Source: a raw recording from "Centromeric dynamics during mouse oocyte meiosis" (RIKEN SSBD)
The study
Confocal time-lapses of mouse oocytes in meiosis, dealing with SUMO, PIAS ligases, Sgo2 and PP2A at centromeres, and with centromeric cohesion.

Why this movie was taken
It is one of several raw recordings of oocytes expressing mNeonGreen-PIAS1-CENP-C, in which the SUMO ligase PIAS1 is fused to the centromere protein CENP-C. The record also holds movies of mNeonGreen-CENP-C without PIAS1, presumably the control. Left panel: fluorescence, the fusion in green and H2B-mCherry (chromosomes) in magenta, a maximum projection of 10 planes 2.7 µm apart, so depth is lost and objects at different heights can overlap. Right panel: transmitted light, middle plane only. Each panel is 30 µm wide (0.068 µm per pixel), so only part of the oocyte may be in view. 59 frames, about 15 min apart, from 0 to 872.7 min; the stage at the first frame is not recorded. Jumps of the whole field are probably the microscope re-centring on the chromosomes. Images are smoothed, gamma 0.8, with one fixed contrast per channel for this movie, so a weak channel may show mostly background; bleaching is uncorrected. Nobody chose this recording for what it shows.

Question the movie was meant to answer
In an oocyte expressing this fusion, where is the green signal over time, and how do the chromosomes behave during meiosis? (Inferred from the record.)

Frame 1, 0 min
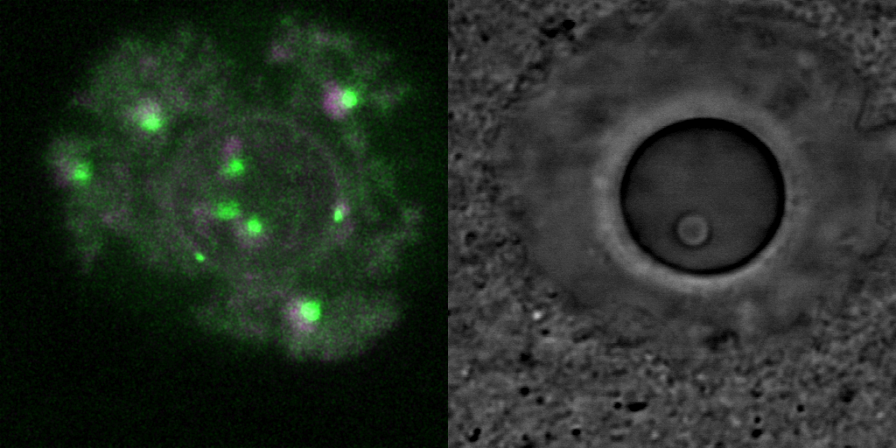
This mouse oocyte is still arrested in meiotic prophase I, with its nucleus, the germinal vesicle, intact: transmitted light shows a smooth nuclear area around one large, round nucleolus containing a small vacuole, and granular cytoplasm outside. Its chromatin is decondensed, with H2B-mCherry spread faintly through the nucleus, a weak rim around the nucleolus and a few denser patches. PIAS1-CENP-C is concentrated in about nine foci, most beside or on those patches, which are probably chromocentres of pericentric heterochromatin. Mouse oocytes carry 20 bivalents and so 40 centromeres, so many foci must be clusters, unless some centromeres are too dim to see. The foci inside the nucleolar outline probably lie above or below it in the projection.

When arrest ends, Cdk1 activity normally dissolves the envelope, chromosomes condense, and a spindle aligns the bivalents. Separase then cleaves arm cohesin, separating homologues at anaphase I, while Sgo2-PP2A protects centromeric cohesin and keeps sister chromatids paired until meiosis II. CENP-C links centromeric chromatin to the kinetochore, so the fusion brings a SUMO ligase there. The experiment probably asks whether excess local SUMOylation disturbs centromeric cohesion, its protection or segregation. SUMO, Sgo2 and cohesin are not labelled here.

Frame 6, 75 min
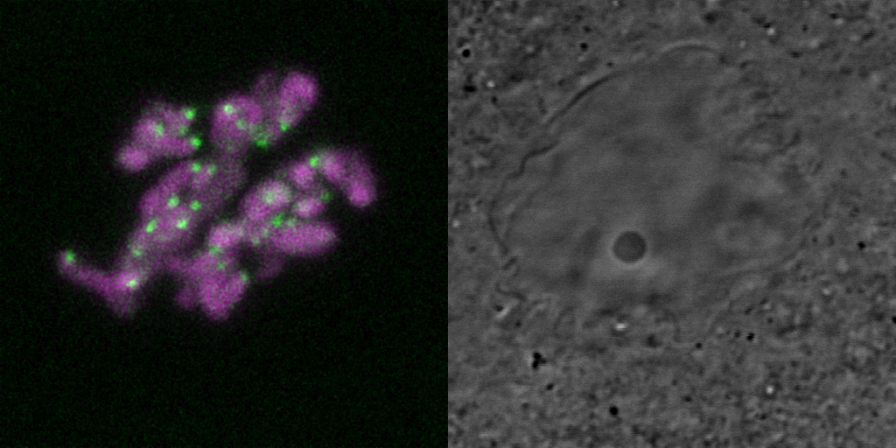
The oocyte has left prophase arrest and is now in early prometaphase I. The nuclear envelope is still smooth and closed at 30 min but has broken down by 45 min, when the nuclear outline is ragged and the large nucleolus has shrunk to a small remnant. This fits rising Cdk1 activity, which disassembles lamina and nucleolus. The diffuse nuclear PIAS1-CENP-C disappears in the same step, probably because its soluble pool mixes into the much larger cytoplasm, while the centromere-bound pool stays.

The chromatin condenses from threads at 45 min into short, thick chromosomes by 75 min, and compaction probably explains much of the brighter H2B-mCherry. As chromocentres come apart, the few large foci give way to more than twenty small, dimmer ones, confirming that the early foci were clusters. The chromosomes gather into a compact but unaligned group; spindle microtubules, unlabelled here, are probably beginning to act on them. A wrinkled line still borders the clear former nuclear area, perhaps envelope remnants.

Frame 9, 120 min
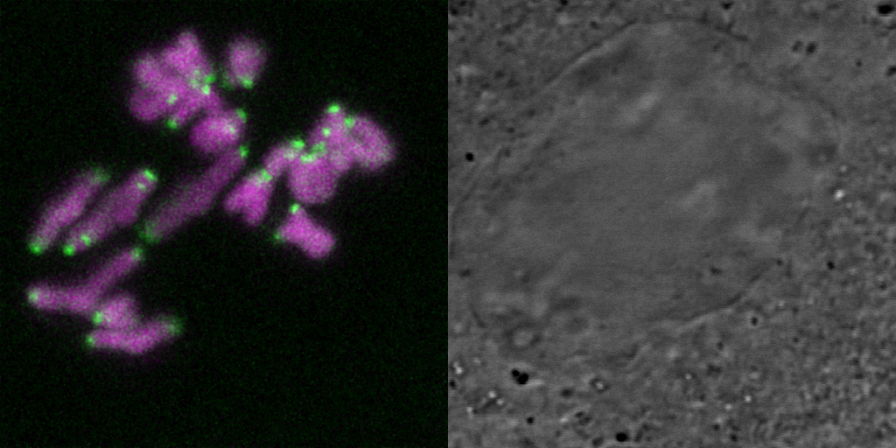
The oocyte is still in prometaphase I, and its compact chromosome group has loosened into separable bivalents. Mouse chromosomes are telocentric, so PIAS1-CENP-C now marks chromosome ends clearly. From 90 to 105 min, several bivalents appear as long rods or an open V with foci at both tips, and by 120 min some rods lie nearly parallel. The likely reading is that homologous centromeres are being pulled apart while chiasmata and arm cohesin, still intact, hold the homologues together. Elsewhere, foci cluster on the inner side of chromosome groups with arms pointing outward, as when kinetochores engage a young spindle and arms are pushed to its surface. Both patterns suggest microtubule forces, but the spindle is unlabelled, and overlap in projection hides some pairings.

No plate has formed. The nucleolar remnant shrinks through 105 min and is absent from the imaged plane at 120 min, probably because it has finished dissolving. The organelle-poor former nuclear area keeps its border and still houses the chromosomes.

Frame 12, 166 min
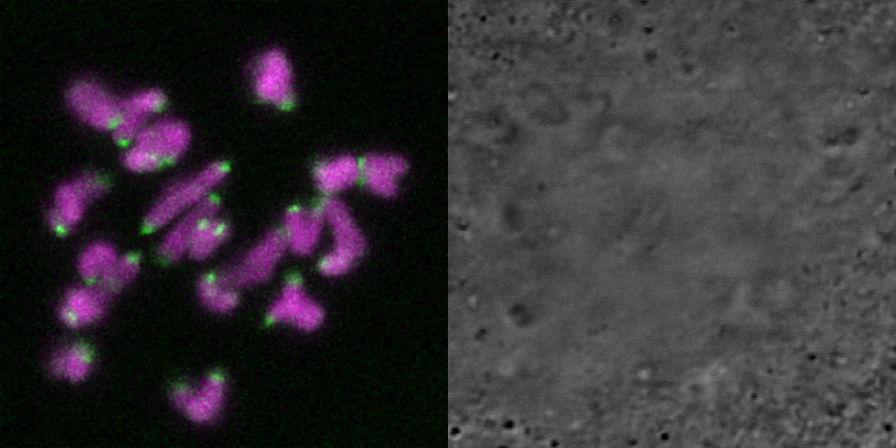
The oocyte remains in prometaphase I, and its chromosome clumps have come apart into mostly separate bivalents. The crowded groups open by 135 min, and by 150–166 min the bivalents lie scattered across roughly 25 µm, with no plate. Several outlying bivalents, clearest at 135 and 150 min, turn paired PIAS1-CENP-C foci inward and their arms outward, while more central rods carry foci at opposite ends. This fits kinetochores engaging a broad, immature spindle that pushes arms to its surface. In other mouse oocytes, microtubules form such a ball before bipolarity is firmly established, but here the spindle is unseen. Rods that ran nearly parallel at 135 min are less uniformly oriented by 166 min, so attachments are probably still being made and lost.

No homologue pair clearly separates, suggesting arm cohesion holds so far, although overlap hides some pairings. The former nuclear border fades by 135 min and is lost from the imaged plane by 150 min, probably as envelope remnants disperse, though a focus shift could contribute.

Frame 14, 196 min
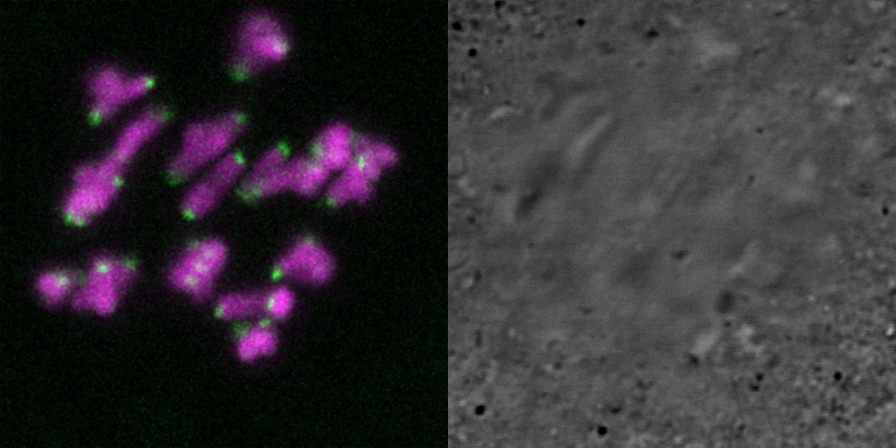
The oocyte is still in prometaphase I, but its bivalents are beginning to share one axis, which suggests that the spindle is becoming bipolar. At 166 min only a few central rods lay parallel. At 181 and 196 min several neighbouring bivalents run in the same direction with PIAS1-CENP-C at opposite tips, as expected if homologous kinetochores are pulled toward opposite poles. Because this order lasts across two frames, these attachments are probably steadier than at 166 min, although the microtubules and poles are unseen.

Alignment is incomplete. The parallel bivalents are not centred on one plane, so there is no plate, and several outliers still turn paired foci inward with their arms outward, suggesting that they have yet to biorient. A crowded group with many foci at 181 min remains hard to resolve at 196 min.

No homologues clearly separate, so arm cohesion apparently still resists the pull. The fusion stays concentrated at centromeres without blocking this early orientation.

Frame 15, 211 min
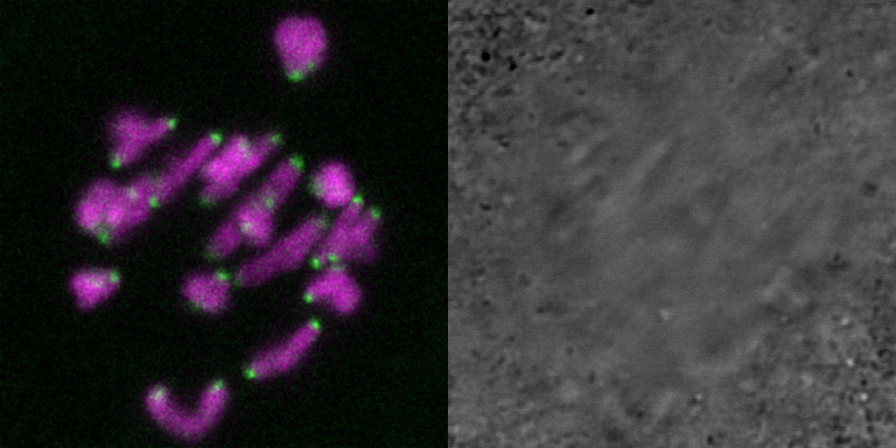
The oocyte is still in prometaphase I, but more of its bivalents now appear bioriented, supporting the view that the spindle is becoming bipolar. The parallel rods, with PIAS1-CENP-C at opposite tips, now form a loose, staggered row across their shared axis, perhaps a forerunner of the plate. A rod at the group's edge has the same orientation. Some central rods look longer and thinner, reaching about 7 µm against roughly 5 µm for a clear rod at 196 min. Kinetochores are probably stretching them toward opposite poles, though tilt and overlap also affect projected length.

Several outliers lag behind. The clearest is a U-shaped bivalent with both centromeres facing the group and its bend outward. Its homologues are evidently still joined away from their centromeres, as expected of a chiasma held by arm cohesion, and its kinetochores have probably not been pulled to opposite poles. No homologue separation is evident elsewhere, so orientation is advancing bivalent by bivalent, well before anaphase.

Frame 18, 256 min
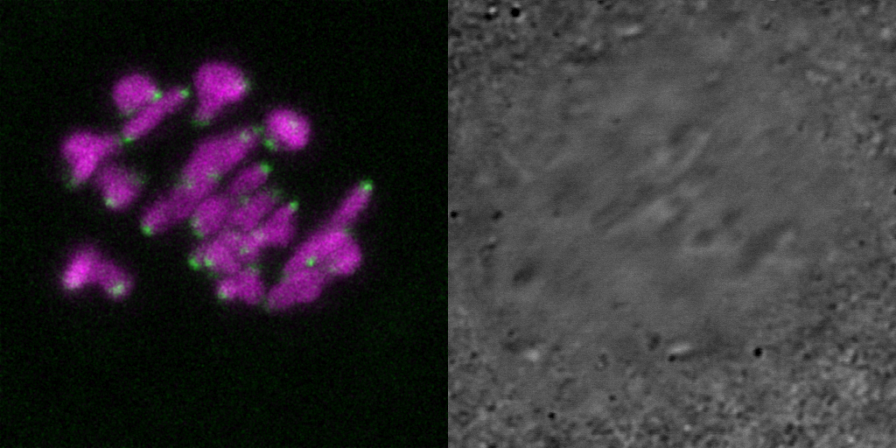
The oocyte is still in prometaphase I, now drawing its bivalents together (congression). The group contracts from about 28 µm across at 211 min to roughly 22 µm at 226 min, then changes little in overall size, while its centre becomes more crowded. By 256 min many rods lie side by side along one axis, with several PIAS1-CENP-C foci at their tips. Opposing kinetochore pulls and chromosome-arm forces probably do this on an increasingly bipolar spindle. The longest bodies contain internal foci, so they are more likely overlapping bivalents than stretched ones.

This row is still not a metaphase plate: it remains staggered, and a loose cluster lags at one end. At 256 min a bent bivalent lies apart on one side, with its bend toward the group; it may have entered the imaged depth or been overlapped before. Its joined shape, and the absence of any clear homologue separation elsewhere, suggest that arm cohesion still holds.

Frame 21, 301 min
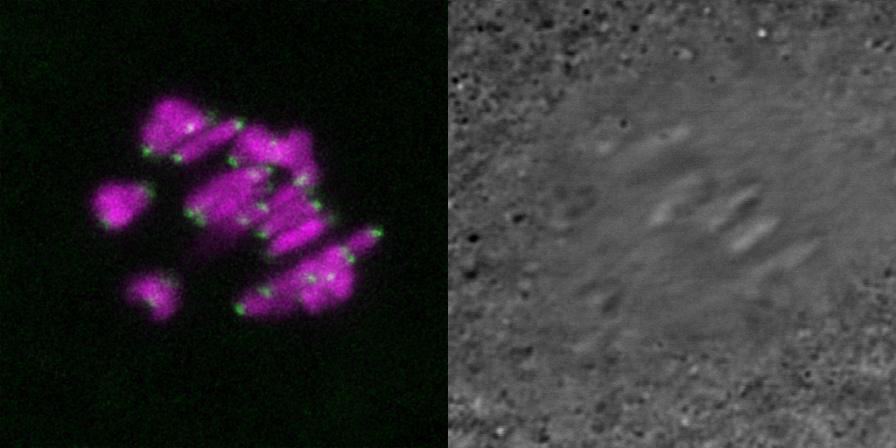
The oocyte is in late prometaphase I and is assembling a recognisable but imperfect metaphase plate. At 271 min the bivalents are still staggered with stragglers on both sides. By 286 min most stand side by side in a band, and at 301 min many rods lie parallel across it, with PIAS1-CENP-C foci along both edges. This is the arrangement expected when homologous kinetochores face opposite poles of a bipolar spindle. It comes roughly four hours after envelope breakdown, within the usual range for mouse oocytes.

Alignment is unfinished: two compact bivalents remain off the band, both on the same side. The bent bivalent opens into a U at 271 min, with its tips facing the group. It may be one of these two, but 15-min steps leave that uncertain. Such outliers probably lack stable attachment to both poles. No homologues clearly separate, so arm cohesion apparently still holds, and the centromere-bound fusion has not prevented most bivalents from aligning.

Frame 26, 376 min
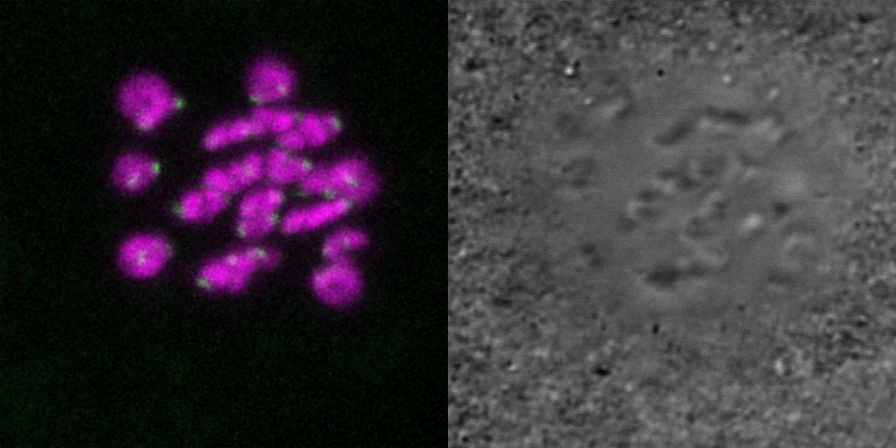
The oocyte probably keeps its metaphase I plate, but the spindle is tilting toward the viewing direction, so the plate is seen increasingly from its face. At 331 min the bivalents form a band about 15 µm deep along their shared axis and 20 µm across it. By 376 min the group is nearly round, about 19 by 18 µm, with gaps between its bodies. Transmitted light agrees: at 301 min mainly central rods lie in the middle plane, but by 376 min most central bodies and several peripheral ones appear there together. A CENP-C control oocyte from the same record passes through a very similar open, round array. Some real loosening cannot be excluded without depth.

About six bodies now surround the rest. Several turn PIAS1-CENP-C foci inward, as expected of bent bivalents at the plate's rim with their arms pointing out of the spindle, so they need not be unattached. One joined clump elongates at 331 min and becomes two bodies, clearly apart by 376 min; overlapping bivalents coming apart as the view tilts is likelier than homologues released early. No two segregating groups form.

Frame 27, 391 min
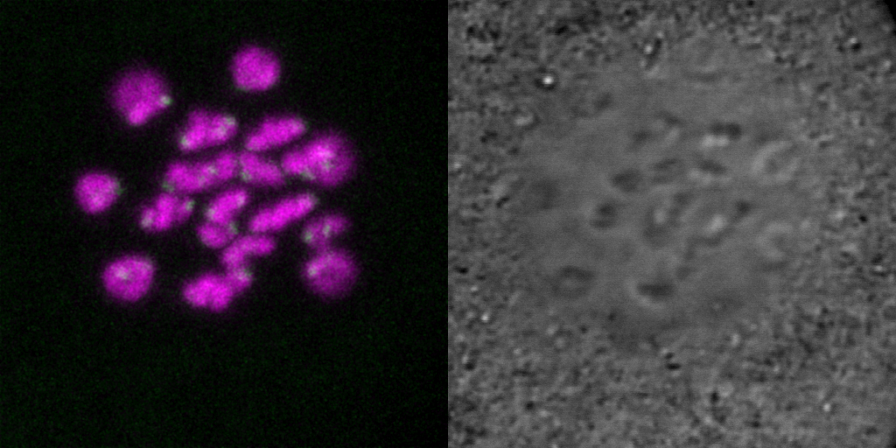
The oocyte remains in metaphase I, and the continuing tilt of its spindle probably separates bivalents that overlapped in a side view of the plate. The long body along one edge at 376 min now resolves into two shorter ones, and the crowded material at the group's centre and lower edge also opens up. Around eighteen bodies are distinguishable, close to the 20 bivalents expected and far short of 40 separated homologues. Several rods still carry PIAS1-CENP-C foci at or near both ends. Together these favour overlapping bivalents coming apart over wholesale cohesion loss, though a few early separations could be hidden by overlap.

Most central rods keep a common axis, as on a bipolar spindle seen obliquely. The scatter of their midpoints in projection does not show failed alignment, because a tilted disc spreads in this way. The rounded outliers persist, and two still turn a focus toward the group. They are probably bivalents at the plate's rim seen nearly end-on, although weak attachment of one or two is possible.

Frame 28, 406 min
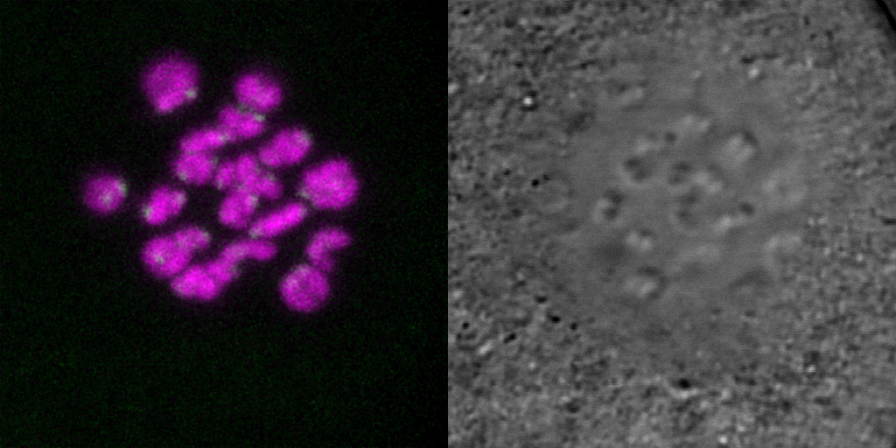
The oocyte is still in metaphase I, with its plate probably seen obliquely from one face. At 391 min, rods lay in near-parallel rows. By 406 min the upper rows have broken up, the centre holds a knot of short bodies, some differently oriented, and other rods keep the old axis. The group stays about 18 µm across, so bivalents are shifting in projection rather than segregating. A spindle tilt would shorten the rods and let their individual lean within the plate stand out; some exchange of kinetochore attachments cannot be excluded without labelled microtubules.

The rounded outliers largely persist, and several still turn a PIAS1-CENP-C focus toward the group, as rim bivalents do when their arms point outward. One now has another body close beside it, with foci between them, but projection could create that contact. Roughly 18–20 bodies remain distinguishable, close to the 20 expected bivalents, which again argues against wholesale homologue separation. The foci look fainter, but bleaching or depth could explain this, so loss of the fusion from centromeres cannot be inferred.

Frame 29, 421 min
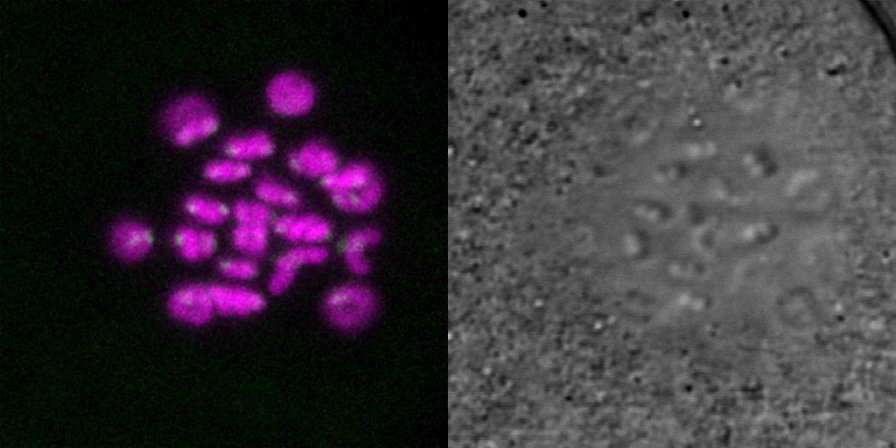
The oocyte is still in metaphase I, and its bivalents now stand mostly apart across a round field, as expected of a plate seen largely from its face. The knot at 406 min opens into short rods, many lying roughly parallel, several with PIAS1-CENP-C at both ends. This fits bioriented homologues on a bipolar spindle that leans toward the viewing direction, which shortens each rod in projection. The group measures about 19 by 18 µm, similar in width to the plate's long side at 331 min. The spread of midpoints is therefore no evidence that congression is failing.

About 20–21 bodies are distinguishable, still against wholesale homologue separation. However, one V-shaped outlier now shows foci at its apex, facing the group, with two arms pointing away. This could be a single homologue whose sister arms have opened but whose centromeres stay joined, which would mean local arm-cohesion loss; a bent bivalent or overlapping bivalents could look similar. Another bent body lies within the group, but its foci are too faint to classify it.

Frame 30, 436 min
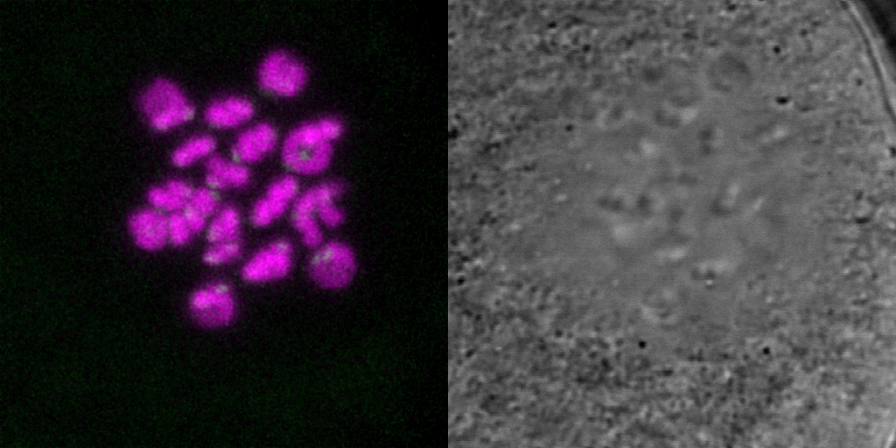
The oocyte is still in metaphase I, and its bivalents share a new axis: the clear rods, roughly parallel at 421 min, now lie turned by about 30–40° in projection. Several outliers also shift around the group in the same sense, though less far, so the spindle has probably rotated or tilted while the attached bivalents followed. A plate moving as one body fits this better than separate reorientation of many loose bivalents.

The group narrows from about 19 to 16 µm across, as an outlier closes on the central bodies and the V-shaped body comes against the bent one; a changing tilt alone could do this. The V's arms remain spread, but its apex is now obscured, so early arm-cohesion loss is still unproven. The long peripheral body has apparently resolved into a rod and a rounded body, as expected of overlapping bivalents. One outlier forms a ring around PIAS1-CENP-C, as expected of a bivalent seen end-on with its kinetochores toward the viewer. About 20 bodies remain distinguishable, again against wholesale homologue separation.

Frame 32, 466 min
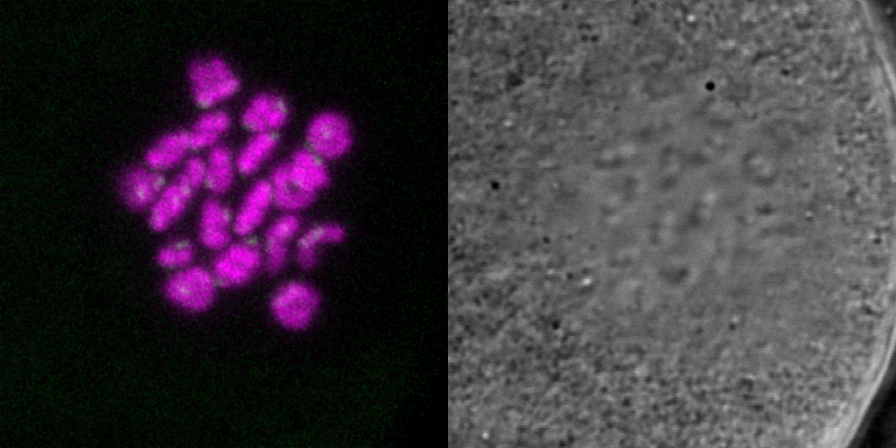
The oocyte is in metaphase I, and at 451 min its plate is seen almost directly from its face: about 20 short, well-spaced bodies fill a round field some 18 µm across, with larger rounded ones mostly around the rim. The spindle has probably tilted toward the viewing direction and, by 466 min, partly back, carrying the chromosomes with it. One rod shrinks from about 4.3 to 2.5 µm, then measures about 4.1 µm when many rods again share an axis. Reversible foreshortening explains this better than rapid compaction or lost tension. A CENP-C control oocyte from the same record shows the same face-on array. Small offsets along the spindle axis would be hidden, so perfect alignment is not shown.

The body count matches the bivalent number in both frames and argues against wholesale homologue separation. The V-shaped body has separated from the bent one, so their contact at 436 min was not stable. Both have thin arms, and PIAS1-CENP-C lies at the V's apex and near the other's kink. They could be two separated homologues with opened sister arms, but bivalents with chiasmata near their centromeres could look similar, so early arm-cohesion loss remains possible, not shown.

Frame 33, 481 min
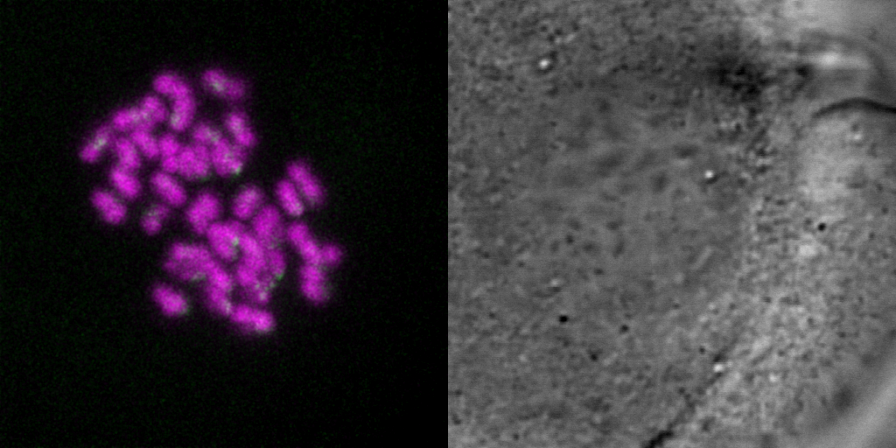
The oocyte has entered anaphase I, splitting its bivalents across the whole group within one interval. About 20 bodies at 466 min become roughly 35 mostly shorter ones by 481 min, closer to the 40 homologues expected if bivalents split. This comes about 7 h after envelope breakdown, a normal time for mouse oocytes; a CENP-C control oocyte filmed the same day separates about 6 h after its own breakdown. Such synchrony points to separase cleaving arm cohesin after APC/C activation rather than gradual cohesion fatigue. The movie does not show that the spindle checkpoint was overridden, because the plate before it was seen mainly from its face.

The chromosomes spread to about 22 µm and form two loose sets that still adjoin in projection, with bodies between them. A spindle seen obliquely would give this picture, and a control anaphase viewed from a similar angle looks as scattered, so disorder cannot be inferred yet. Some bodies lie as close parallel pairs, which could be sister chromatids with opened arms. Sparse PIAS1-CENP-C foci and overlap leave it unclear whether centromeric cohesion holds everywhere. The cell surface now looks indented nearby, perhaps early polar-body formation, though a field shift complicates this.

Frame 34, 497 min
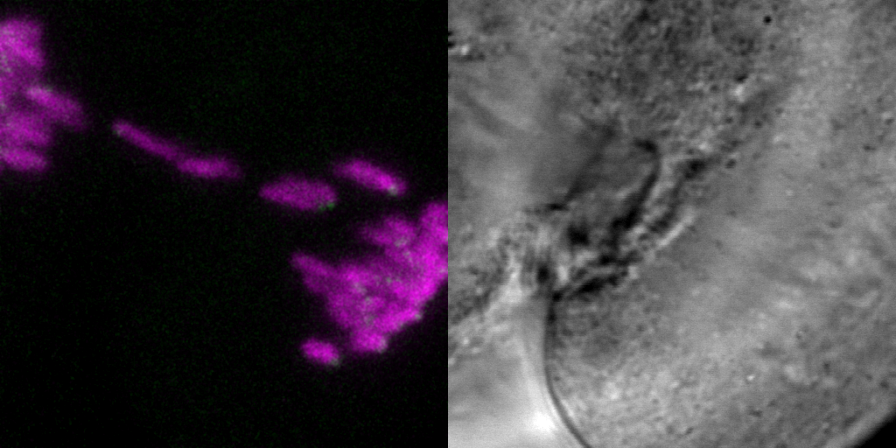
The oocyte has moved from early to late anaphase I within one interval, confirming the segregation begun at 481 min. Its chromosomes now form two compact sets with at least 14 µm between their facing edges, although the field cuts off both. So wide a separation probably reflects spindle elongation as well as kinetochore pulling.

Segregation is incomplete: several chromosomes lag between the sets. Two on one side carry PIAS1-CENP-C at the end facing the nearer set, and the slender body opposite has a focus facing the other set. Their arms trail, as expected of kinetochore-led movement. The slender body, about 9 µm long, could be two chromosomes overlapping end to end or homologues still joined. One broad laggard has two adjacent foci, consistent with sister centromeres still together, but the thinner bodies could be single chromatids.

A deep cleft and folded membrane now lie between the sets, probably the furrow cutting off the first polar body. The laggards lie near it and could be trapped.

